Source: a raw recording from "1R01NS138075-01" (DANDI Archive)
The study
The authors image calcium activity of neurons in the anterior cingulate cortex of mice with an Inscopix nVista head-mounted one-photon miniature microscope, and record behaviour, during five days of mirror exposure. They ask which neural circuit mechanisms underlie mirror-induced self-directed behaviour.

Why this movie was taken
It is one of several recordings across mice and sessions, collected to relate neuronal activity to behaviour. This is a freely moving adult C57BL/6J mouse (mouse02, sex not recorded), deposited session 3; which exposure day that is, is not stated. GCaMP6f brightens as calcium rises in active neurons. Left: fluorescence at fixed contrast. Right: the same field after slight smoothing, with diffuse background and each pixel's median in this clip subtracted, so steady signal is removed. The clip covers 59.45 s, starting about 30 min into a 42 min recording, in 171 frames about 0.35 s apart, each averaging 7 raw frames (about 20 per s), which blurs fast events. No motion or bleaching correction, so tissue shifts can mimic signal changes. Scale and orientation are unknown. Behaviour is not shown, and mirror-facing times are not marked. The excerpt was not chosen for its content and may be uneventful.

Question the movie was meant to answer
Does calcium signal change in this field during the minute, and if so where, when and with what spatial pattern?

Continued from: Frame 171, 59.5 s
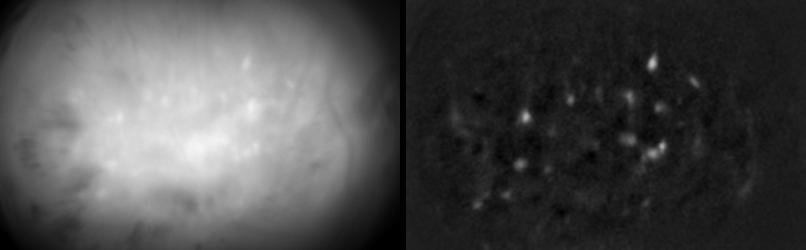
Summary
Anterior cingulate neurons report firing through calcium: bursts open voltage-gated channels, GCaMP6f brightens, and the signal decays as calcium is cleared. Throughout this minute, a small, changing subset of cells was active. Many somata carry long, nearly parallel processes, so they are probably pyramidal neurons with apical dendrites, which in the mouse cingulate point toward the midline [PMC5919951].

The initially active set turned over within three seconds and fell into a lull near 4.2 to 4.5 s. Broader recruitments followed near 6 and 11–12 s. The broadest ran from 25 to 28.5 s, with about twice the usual number of active somata, and included a central chain of softer, probably deeper cells. A few neurons held high calcium for one to several seconds, notably around 31–33, 41.6–43.4 and 49.7–51.4 s, through sustained or repeated bursts. Local groups were recruited cell by cell, including one that flared together near 34.5 and 38.5 s and partly again at 47.6–47.9 s, and a final row from 53 to 58 s. Tissue movement, strongest near 21 s, intermittently blurred onsets.

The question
Yes: calcium signal changes throughout the minute, mostly in soma-sized spots dispersed across the field. The frames at 0.0, 14.0, 27.3, 42.7 and 59.5 s show largely different active sets. Isolated transients typically rise over 0.7 to 1 s and halve in 0.75 to 1.25 s, while the strongest cells stay bright for several seconds. About eleven somata are active at a typical moment, ranging from six to twenty-five. That range only slightly exceeds what independently timed cells would give, so the pattern is mainly sparse and staggered, with occasional local clusters (27.3 s) and no clear travelling front.

The movie answers the question clearly for the presence and general pattern of change, but partly for exact timing and cell identity, because of movement, overlapping light, averaging and the display ceiling in the brightest cells. Marginal streaks are mostly displacement. It says nothing about mirror behaviour.

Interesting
1. Four neurons flared together near 34.5 and 38.5 s, and three of them again at 47.6–47.9 s. Their signals correlate more than time-shifted copies do, but they were picked by eye. Small tissue shifts accompany the flares, yet the cells stay dark during the larger shift at 21 s, so displacement alone does not explain them. This could be a loose ensemble with shared, perhaps movement-related, input. Confidence is low to moderate. Motion-corrected, demixed traces from the full recording, aligned to behaviour, would test it.

2. Some neurons held calcium for seconds while neighbours fired briefly, and several long transients resolve into separate bursts (49.7 and 51.4 s; 53.5, 55.3 and 57.7 s). This could reflect persistent or repeated firing, different cell types or different indicator levels. I am confident of the difference in duration, not its cause. Simultaneous electrophysiology and cell-type-specific expression could separate these.

3. Probable apical processes lost their signal before their somata in all nine events measured: scaled to their own peaks, processes halved in about 0.5 s and somata in about 0.95 s. Weaker signal alone would not give this, so thin dendrites may clear calcium faster, or somatic light may include slower out-of-focus glow. Confidence in the difference is moderate, in its cause low. Two-photon imaging of soma and dendrite in sparsely labelled cells would test it.

